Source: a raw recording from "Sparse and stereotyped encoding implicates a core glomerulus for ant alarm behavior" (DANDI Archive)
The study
The authors image odour-evoked calcium signals in the antennal lobe, the brain's first smell centre, of living clonal raider ants (Ooceraea biroi). They ask how alarm pheromones are represented across its glomeruli and how alike this is between individuals.

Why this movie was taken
It is one of many recordings in the unilateral alarm pheromone set, made across ants, odours and concentrations, with paraffin oil as negative control; it was not chosen for what it shows. A 92-99-day-old adult worker expresses GCaMP6s (brighter when calcium rises) in olfactory sensory neurons, whose axons end in the glomeruli. 12% 6-methyl-5-hepten-2-one is given from 2.3 to 7.3 s. Right antennal lobe; nominally up is lateral and right is anterior, but the picture may be rotated or mirrored. Left: fluorescence, dim planes brightened. Right: largest rise over the first two volumes, black 0% or less to white +186%; falls are not shown, and movement or depth drift can cause speckle, patches or bright edges. Maximum projection of 8 of 33 planes (35-140 µm deep, 15 µm apart), so depth is lost. 40 volumes, about 1.2 s apart, 0-47.18 s; 0.385 µm per pixel. Sideways movement is cancelled in each plane; bleaching is not corrected.

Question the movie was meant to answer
Does fluorescence in the antennal lobe change around this odour pulse, and if so where, when and for how long?

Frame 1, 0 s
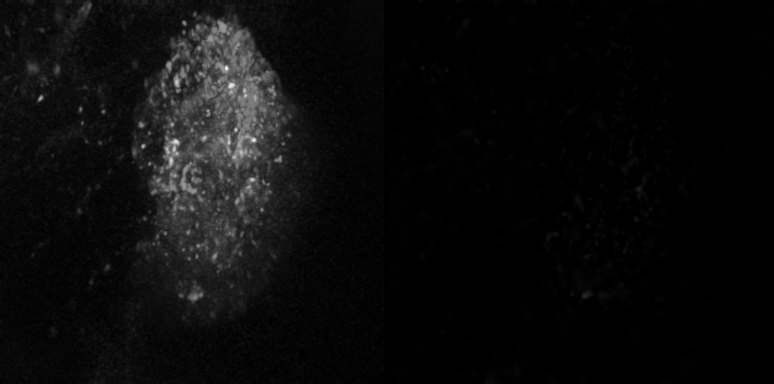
The antennal lobe of this ant is at rest, still more than two seconds from the odour. It is the relay where olfactory sensory neurons from the antenna hand their signals to projection neurons and local interneurons. In insects generally, neurons carrying the same odorant receptor converge on the same glomerulus, so an odour becomes a pattern of active glomeruli; clonal raider ants have about 500 of these. Because GCaMP6s sits only in the sensory neurons, the signal reports calcium in their axons and terminals, the input to the lobe rather than its output.

Resting GCaMP6s fluorescence fills an elongated, grainy lobe packed with sensory terminals, and sharply brighter puncta probably mark axon bundles, varicosities or accumulated reporter. Individual glomeruli are hard to separate because the projection overlays several depths. The rise map is almost empty, with only faint flecks scattered through the lobe, as expected since this volume is part of its own baseline; these look like noise or slight movement, not firing.

The coming pulse of 6-methyl-5-hepten-2-one, a ketone used as an alarm pheromone, asks whether its receptors feed a few glomeruli or many, and how long their terminals stay loaded with calcium.

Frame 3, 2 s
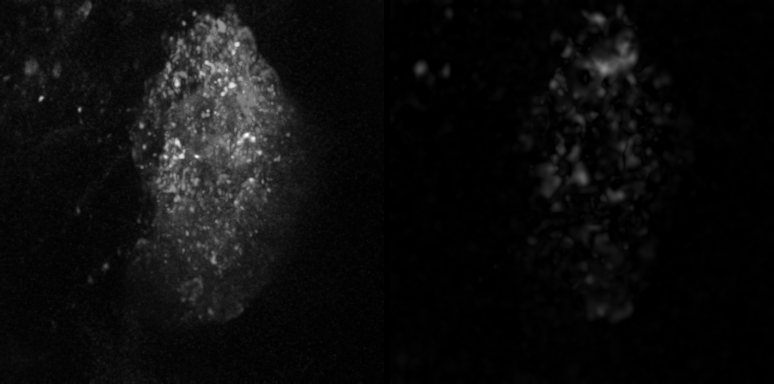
The antennal lobe is moving through the focal planes before any odour can act, so this interval does not yet show a clear olfactory response. Apparent rises now dot nearly the whole lobe, with the broadest patch near its nominally lateral end and a wedge in the posterior half. However, the anatomy had already changed between the two baseline volumes: at the medial end a compact bright structure thinned to a faint rounded outline between 0 and 1 s, and puncta rearranged elsewhere. The rise map hid that step because both volumes make up its baseline. Separate spots outside the lobe brighten too. Sensory terminals loading with calcium should brighten in place, as whole glomeruli, whereas this mixture fits moving tissue. A start before the valve opens argues against airflow or odour as the trigger; the ant's own muscles or drift at the start of the scan are likelier.

An early input to a few glomeruli, particularly in the lateral patch, could be hidden in this. Receptor binding, spiking and GCaMP6s can act within a second, but this volume barely overlaps the start of the pulse. A genuine response should strengthen in fixed, glomerulus-sized territories while the odour continues.

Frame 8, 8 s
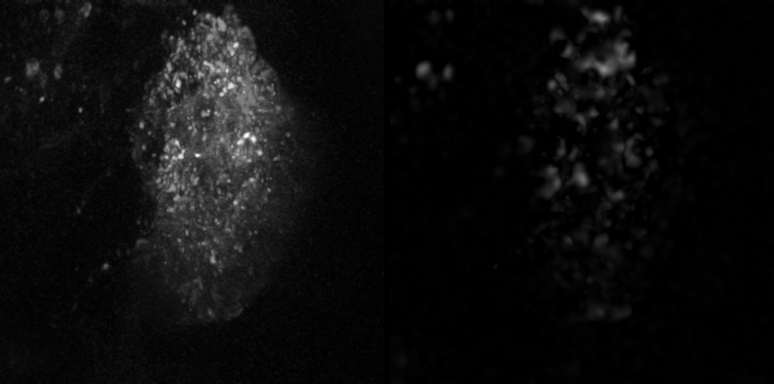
The antennal lobe shows no clear, sustained rise in sensory input during the alarm pheromone pulse; tissue movement probably still dominates. The scattered rises nearly vanish at 4 s, return at many of the same places at 5 s, weaken at 6 s and recover by 7-8 s. Sensory terminals driven by a steady odour should gain calcium and hold or gradually adapt. Losing and regaining signal together across the lobe better fits it rocking through the focal planes, perhaps with muscle contractions, so the 2 s shift was probably not a single displacement.

The nominally lateral patch persists even when most other spots fade, leaving a local odour response possible. However, it also dims at 4 and 6 s, does not grow steadily, and remains at 8 s, just after the pulse. GCaMP6s decay could explain that last point, but spots outside the lobe persist too, favouring a changed depth. A weak response in a few glomeruli could still be hidden.

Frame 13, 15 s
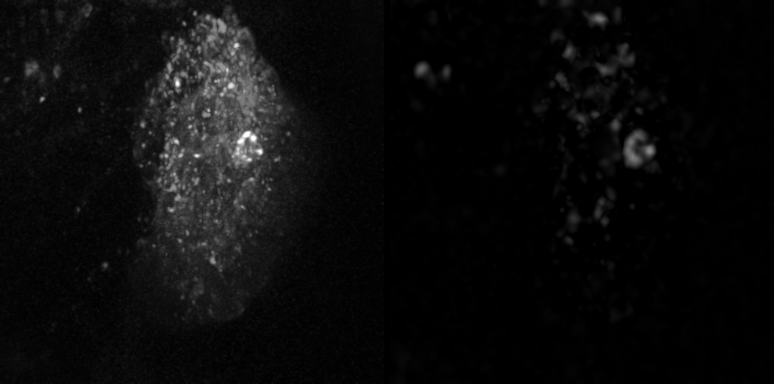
One glomerulus-sized group of sensory terminals is now probably gaining calcium on its own, and this is likely the odour response. A faint arc at 8 s, in the anterior half of the lobe midway along its length, strengthens to a nearly closed ring by 15 s, about 13 by 15 µm, and its puncta brighten in the fluorescence image too. Its anterior part keeps growing at 11 s, when most other rises dim, and the whole ring outlasts them as they fade after 12 s, so the shared rocking cannot easily explain it. The ring shape would fit sensory terminals concentrated in a glomerulus's outer shell, as in some other insects.

Most of the growth follows the odour's nominal end at 7.3 s, but that lag is not unusual for this preparation. In a second trial of the same odour in this ant, a ring at the same place also emerges at about 10 s, and a companion study with this method takes volumes 1-5 as baseline and 9-14 as the peak (PMC11265976). Odour travelling through the tubing, slow build-up at the antenna or slow GCaMP6s could all contribute. The lateral patch dims and recovers with the motion, weakening its case as a response, while the persistent spots outside the lobe suggest the tissue remains displaced.

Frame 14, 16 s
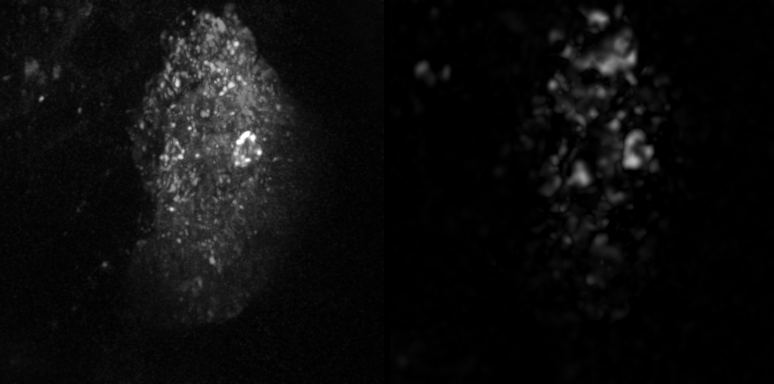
The antennal lobe has probably moved through the focal planes again, nearly nine seconds after the odour ended. Within one volume, rises reappear across much of the lobe, the lateral patch returns to about its earlier extent, and the compact wedge in the posterior half, roughly level with the ring, brightens again. Such an abrupt, lobe-wide return has no odour onset to drive it and repeats the swings seen during the pulse, which further weakens those as olfactory responses. The wedge was present at 2, 5 and 7-12 s and almost gone at 4 and 15 s, always in step with the lobe, so it is probably displaced tissue and not a second active glomerulus.

The ring-shaped group of sensory terminals stays bright through this shift, so it remains the best candidate for real calcium entry. Its outline narrows, though, with the medial part strengthening and the anterior spot weakening. That redistribution probably reflects a different slice through the same glomerulus, so its brightness now mixes calcium with depth and this one step cannot be read as further growth.

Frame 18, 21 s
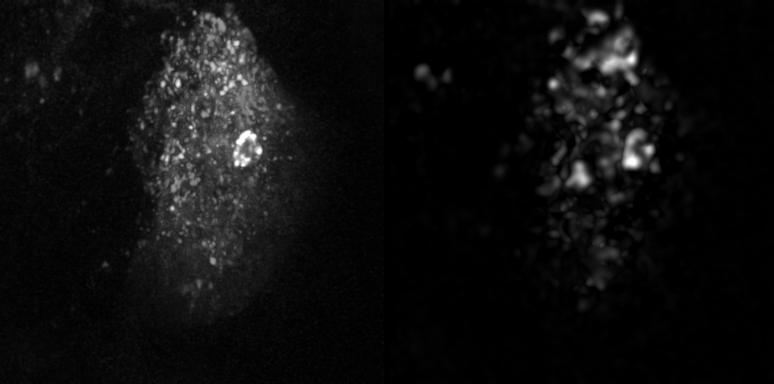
The ring-shaped group of sensory terminals keeps gaining signal while the antennal lobe rocks beneath it. Averaged over the ring, the rise goes from about 45% at 16 s to 70% at 21 s, and it is stronger at 19 s, a dim volume, than at 17 s. Its anterior spot, which moves least with the rocking, climbs with the rest. Part of this may be displacement, because the other raised regions also deepen, but continued calcium entry is the simpler reading. In a repeat trial of this odour in the same ant, the ring also grows over this period. Almost 14 s after the odour, GCaMP6s decay alone should not sustain it, so lingering odour or ongoing firing is needed.

Elsewhere the rocking nearly alternates volume by volume: rises weaken together at 17 and 19 s and return at 18 and 21 s, strongest in the lateral patch. Sensory terminals should not lose and regain signal this fast in unison, so rhythmic movement, perhaps from muscle or haemolymph pumping, is likelier, and volumes 1.2 s apart could undersample a faster rhythm. The posterior wedge keeps its shape through the dim volumes, but it also gains and loses with the lobe, so a deepening displacement explains it best.

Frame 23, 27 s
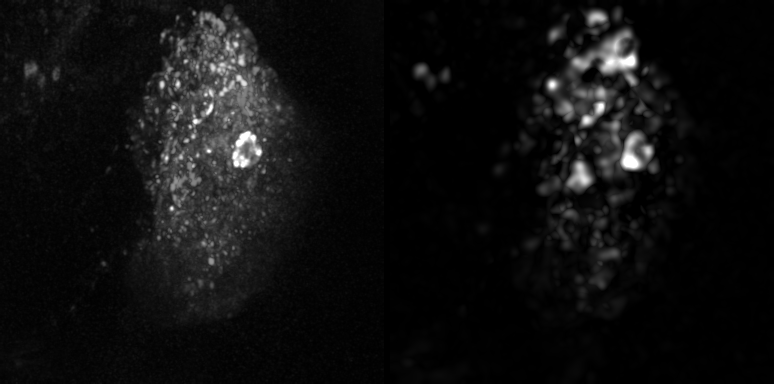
A second small group of sensory terminals may now be gaining calcium, far too late for the odour pulse to drive it directly. A short, curved row of puncta, lying between the lateral patch and the ring and wedge, is faint at 24 s, clearer at 25 s and strong by 27 s, in the fluorescence itself as well as the rise map. It grows at 25 s while the patch and wedge dim and the ring merely holds, so it does not simply follow the shared rocking, which continues more weakly. Its onset, about 17 s after the pulse ended, favours spontaneous firing of one receptor class or slow local drift bringing a bright axon bundle or glomerular rim into focus. A repeat trial of this odour in the same ant shows no such step there, which also speaks against an odour response.

The ring-shaped group approaches a plateau at a mean rise of about 80%, strongest medially, and the wedge keeps its shape. The row shows that late rises need not come from odour, but the ring differs in reappearing at the same place and a similar delay in the repeat trial.

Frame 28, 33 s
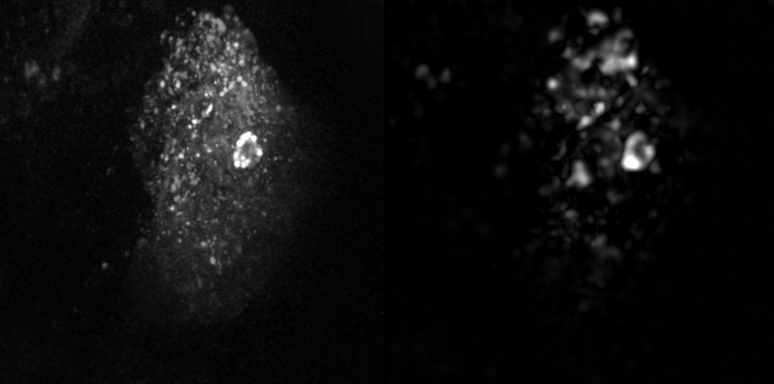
The antennal lobe is nearly still from 27 to 31 s, and most of its raised regions hold a plateau instead of decaying. This fits tissue that has settled at a depth different from its baseline, since the spots outside the lobe stay raised too. The curved row of puncta behaves differently: it peaks at 27 s and loses about a fifth of its rise by 31 s, although the lateral patch and wedge are as strong then as at 27 s. A transient burst of firing followed by slow clearance would look like this, as would a slow local drift out of focus.

At 33 s another shared dip arrives: the lateral patch, the isolated spot beside it and the posterior wedge each weaken by about a third, as expected of displaced tissue. The ring-shaped group of sensory terminals barely dims, again separating from the rest, although its medial end is at the top of the display range and small losses there would not show. Some 25 s after the odour, its steady level requires continued calcium entry, probably from lingering pheromone or prolonged firing. A bright glomerular shell lying well within the focal plane could also resist small movements.

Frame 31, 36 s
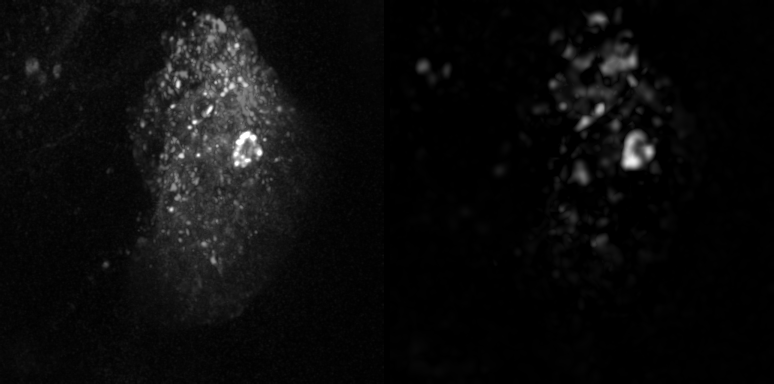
The antennal lobe seems to be moving partway back toward its baseline depth. Its raised regions barely change at 34 s, then dim at 35 s and more clearly at 36 s. The posterior wedge, the lateral patch, the isolated spot beside it and the faint rounded area between wedge and ring all fade together. Calcium clearance could take a couple of seconds, but unrelated groups of terminals should not clear it in step, so this fits another swing of the tissue. The spots outside the lobe do not dim, so the motion is probably a tilt or local deformation rather than one uniform shift.

The ring-shaped group of sensory terminals stays bright, losing an eighth of its mean rise, mainly at its medial end, while the other regions lose about half or more. The curved row of puncta goes on fading and is now at about half its 27 s peak, partly with the swing but partly as a continuation of its earlier decline. Nearly 29 s after the odour, sustained calcium remains likely in the ring, whereas the row looks more like a passing event.

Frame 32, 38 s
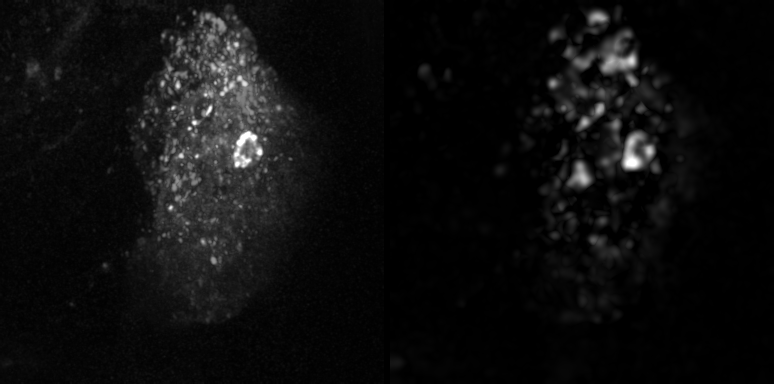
The antennal lobe has probably swung back toward its displaced depth within a single volume, so the return toward baseline I suggested at 36 s was only another phase of the rocking. The posterior wedge, the lateral patch, the isolated spot beside it and the faint rounded area next to the ring all recover together, and weak flecks return far into the medial half. Recruitment of so many unrelated groups of sensory terminals at once, about 30 s after the odour, is unlikely. The spots outside the lobe dim as the lobe brightens, the reverse of the last interval's contrast, which supports tilt or local deformation over one uniform shift.

The wedge follows this swing closely, as displaced tissue should. The ring-shaped group of terminals changes little, brightening by about a tenth, mostly at its medial end. The curved row of puncta regains only a little and stays near half its 27 s level, so its fading is not just a phase of the rocking. Sustained calcium remains likely in the ring.

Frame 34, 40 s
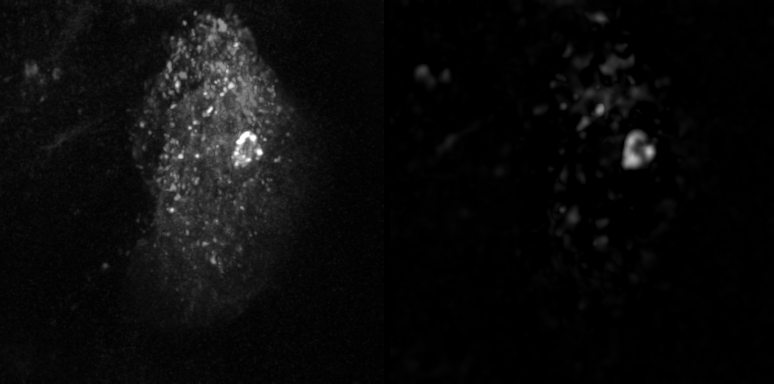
The antennal lobe makes its most complete swing of recent volumes, and this separates moving tissue from possible sensory activity better than before. Rises weaken at 39 s, the wedge by over a third, then collapse together at 40 s: the posterior wedge disappears, the faint rounded area beside the ring goes with it, and the lateral patch leaves only traces. In the fluorescence, a dark gap opens along the posterior side of the lobe while the spots outside it brighten slightly and a faint fibre there lengthens, so tissue is moving or tilting, not simply returning to baseline. The wedge is therefore best read as displacement.

The ring-shaped group of sensory terminals survives almost alone, losing brightness mainly at its medial end, which suggests that movement had inflated that part. Its persistence strengthens the case for lasting calcium elevation in one glomerulus, although a locally deformed, bright shell could still mimic it. The curved row of puncta dims, so displacement probably contributed there too. Nearly 33 s after the odour, lingering pheromone and ongoing firing remain indistinguishable as causes of the ring's signal.

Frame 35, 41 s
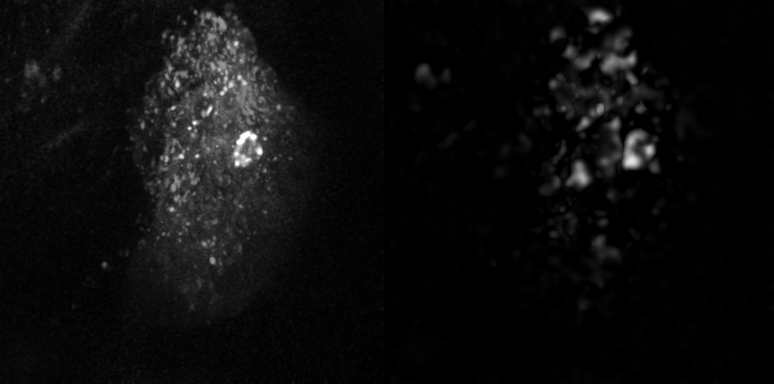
The antennal lobe has swung back to its displaced position within one volume, undoing the 40 s collapse. The posterior wedge returns with its familiar shape, along with the faint rounded area beside the ring and much of the lateral patch, while the dark gap along the lobe's posterior side narrows and the fibre outside shortens. To do this with calcium, many unrelated groups of sensory terminals would have to empty and refill together within about two volumes, with no odour to time them; tilting tissue explains it more simply and further supports reading the wedge as displacement.

The ring-shaped group of terminals keeps its outline through both halves of the swing, and its medial end regains brightness, confirming that movement modulates that part. The rest changes little, so a lasting calcium rise in one glomerulus remains likely. The curved row of puncta regains most of what it lost at 40 s, yet stays below half its 27 s peak: the quick dip was movement, whereas the slower decline may be calcium clearing. The ring is also about a quarter below its 31 s level, perhaps the start of a slow decay some 34 s after the pulse, with displacement and bleaching contributing.

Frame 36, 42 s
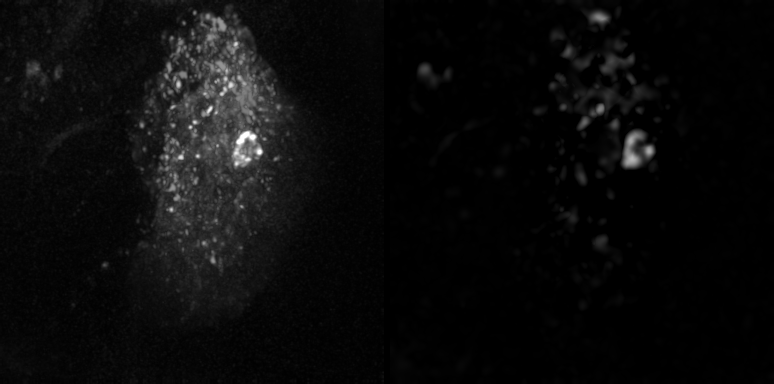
The antennal lobe is swinging away from its displaced position again, the second such swing in about three volumes. The posterior wedge all but disappears within one volume, leaving a thin remnant of a different shape. The faint rounded area beside the ring fades with it and the lateral patch loses much of its strength, though less than at 40 s. Outside the lobe, a faint fibre, perhaps a trachea or muscle strand, changes from a short streak to a longer arc. That places movement in the surrounding tissue too and makes synchronous calcium clearance from unrelated sensory terminals unlikely.

The ring-shaped group of terminals keeps its outline and stays the brightest structure, dimming by about a fifth. The curved row of puncta drops by over a quarter, back to its 40 s level. Lasting calcium elevation remains likely in the ring. It is slightly weaker than in the 40 s swing although the wedge and patch are not, which hints at slow decay beneath the movement, but one such comparison cannot establish it.

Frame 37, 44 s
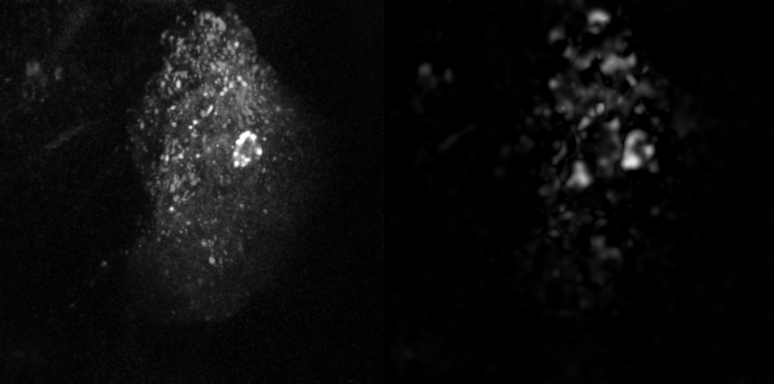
The antennal lobe has rocked back to its displaced position, completing a second out-and-back swing since 40 s. The posterior wedge returns within one volume at its usual place and shape, the rounded area beside the ring and the lateral patch refill, and weak flecks spread into the medial half. The fibre outside the lobe shortens from an arc to a straight streak, so surrounding tissue moves in step. A repeatable mechanical cycle, perhaps driven by muscle or haemolymph pumping, explains this better than sensory terminals refilling with calcium more than 36 s after the odour. The near-alternation of volumes may undersample a faster rhythm.

The ring-shaped group of terminals keeps its outline and brightens again, almost entirely at its medial end, so much of its dimming at 42 s was movement. Its anterior spot hardly recovers, so part of the loss may be real decay. The curved row of puncta brightens with the lobe, as it dimmed with it at 42 s. A lasting calcium rise in the ring's glomerulus remains the best reading.

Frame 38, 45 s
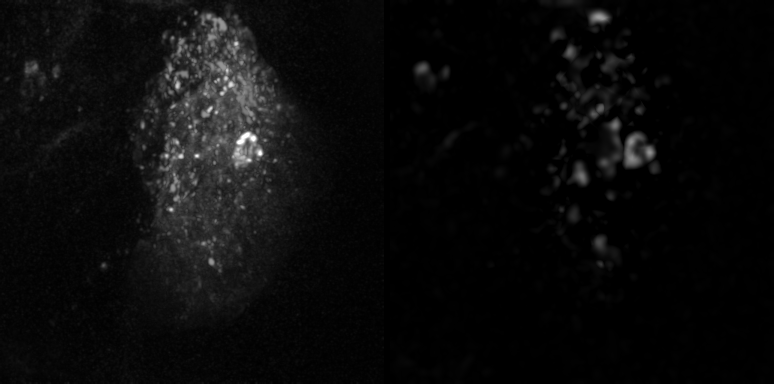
The antennal lobe is tilting away from its displaced position for a third time since 40 s, but only partway. The lateral patch breaks up into weaker flecks and the posterior wedge dims while keeping its shape. Outside the lobe, the spots brighten and the fibre lengthens and begins to bend again, so the surrounding tissue moves with the lobe.

The rounded area beside the ring, which nearly vanished with the wedge in earlier swings, loses only about a fifth this time. In the medial half, diffuse flecks give way to a few compact spots. These differences could mean a few groups of sensory terminals carry their own calcium, but a swing that stops at a different depth or tilt would do the same, and one volume cannot decide.

The ring-shaped group of terminals keeps its outline and loses brightness mostly at its medial end, its usual movement pattern. Yet it is now weaker than in the 40 and 42 s swings, which emptied the wedge more completely, so movement alone may not account for the loss and its calcium is probably starting to fall. The curved row of puncta sinks to about a quarter of its 27 s peak.

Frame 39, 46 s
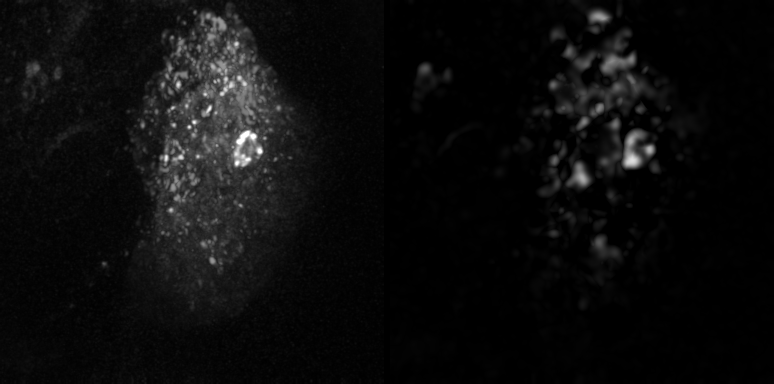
The antennal lobe has swung back toward its displaced position, completing a third out-and-back cycle since 40 s. The lateral patch refills, the posterior wedge brightens in its usual shape, and the outside spots dim slightly while the fibre stays arched. The compact medial spots of 45 s mostly fade or blur into weak flecks, so they were probably slices through moving tissue rather than separately active sensory terminals. The rounded area beside the ring fails to follow, gaining nothing, perhaps because it lies at a depth this tilt hardly affects.

The ring-shaped group of terminals brightens most at its medial end, its usual movement pattern, while its puncta form a fuller loop in the fluorescence. It does not regain its earlier strength: its mean rise, about 55%, is a fifth below that at 35 s, when the wedge was equally strong. Slow decay probably contributes, with bleaching and a weaker lateral patch leaving some doubt.

Nearly 39 s after the odour, the lobe has shown one probable response, a glomerulus that gained calcium from about 8 s and held it for tens of seconds. Its late growth keeps it from being locked to the nominal pulse.

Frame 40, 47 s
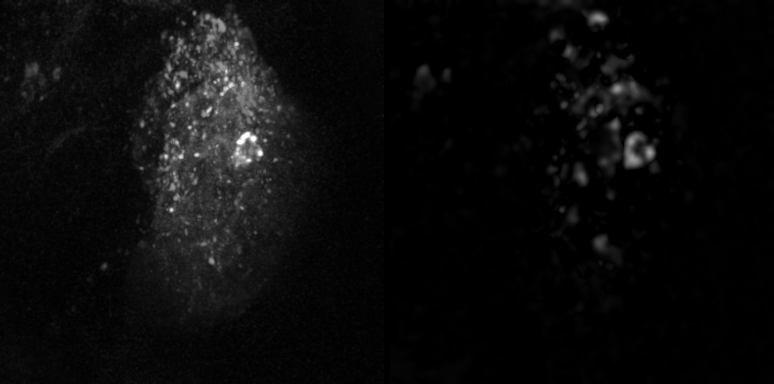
The antennal lobe is tilting away from its displaced position again as the recording ends, the fourth such swing since 40 s. The lateral patch breaks into weak flecks, and the posterior wedge dims and narrows. Compact medial spots stand out as they did at 45 s, so they recur with this phase of movement rather than marking independently active sensory terminals. The swing is not an exact repeat: the fibre outside the lobe fades instead of lengthening, and a small area between the lateral patch and the ring brightens. The rounded area beside the ring again loses only about a fifth.

The ring-shaped group of terminals keeps its outline and dims most at its medial end, as in earlier swings, so this last step is mostly movement. Compared with the 40 and 42 s swings, however, it is weaker, consistent with a slow fall in calcium. Almost 40 s after the odour, the ring remains the only good candidate for a response. It rose late and is still well above baseline, and its return at the same place and similar delay in a repeat trial makes the odour its probable cause. A weak response elsewhere could be hidden by the movement.

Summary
Olfactory sensory neurons carry odour signals from the antenna to the antennal lobe, where their terminals form glomeruli. GCaMP6s reports calcium in these terminals, the lobe's input. The lobe was already moving between 0 and 1 s, before the odour. From 2 s, rises appeared across the lobe and outside it, then waned and returned together at 4-8 s. They kept doing so long after the odour, most clearly at 40-47 s, so the lobe was probably rocking or tilting through the focal planes.

One ring of terminals, about 13 by 15 µm, behaved differently. It was faint at 8 s, nearly closed by 15 s, grew to a plateau near 27 s (mean rise about 80%) and was weaker but still bright at 47 s, even when other rises collapsed at 40 s. This is probably lasting calcium entry in one glomerulus. A curved row of puncta appeared at 24-27 s, then faded to about a quarter of its peak by 45-47 s. The posterior wedge came and went with the rocking from 2 s on, so it was probably displacement.

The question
Yes, probably in one glomerulus. Most changes after 2 s come from movement: they swing together, involve structures outside the lobe and continue long after the pulse.

The likely response is the ring in the anterior half, midway along the lobe. It emerges at 8-10 s, grows until about 27 s, holds to about 31 s, then declines slowly and outlasts the movie (compare 0, 16, 27 and 47 s; it survives the swings at 40 and 42 s). Most of its growth follows the nominal odour offset at 7.3 s. A second trial of the same odour in this ant shows a ring at the same place, emerging at about 10 s and lasting over 30 s. With another alarm pheromone, 4-methyl-3-heptanone, the strongest rise is in a neighbouring spot and the ring's site responds less, although the lobe moves there too. The odour link is therefore probable, but no paraffin-oil trial was compared. One strong glomerulus fits the sparse alarm pheromone responses reported in this species (PMC11265976). Weak or brief responses elsewhere could be hidden.

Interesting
1. The ring rises late and stays bright for over 30 s. Its sensory neurons may keep firing, or pheromone may linger at the antenna. Confidence in real calcium entry is high; in an odour cause, moderate to high; in the reason for the delay, low. Paraffin oil trials, a calcium-insensitive second fluorophore and a photoionisation detector at the antenna would separate these.

2. The lobe rocks repeatedly, near-alternating between volumes at 40-47 s. Muscle contraction or haemolymph pumping could drive it. Movement is likely, its source a guess, and 1.2 s sampling may hide a faster rhythm. Fast single-plane imaging with simultaneous video of the ant, then muscle immobilisation, would test this.

3. The curved row of puncta brightens about 17 s after the pulse, while the wedge and lateral patch dim slightly, and then fades steadily; the repeat trial shows no such step. It could be spontaneous firing in one receptor class or drift of an axon bundle through focus; confidence in firing is low to moderate. Odour-free recordings with three-dimensional motion correction could decide.

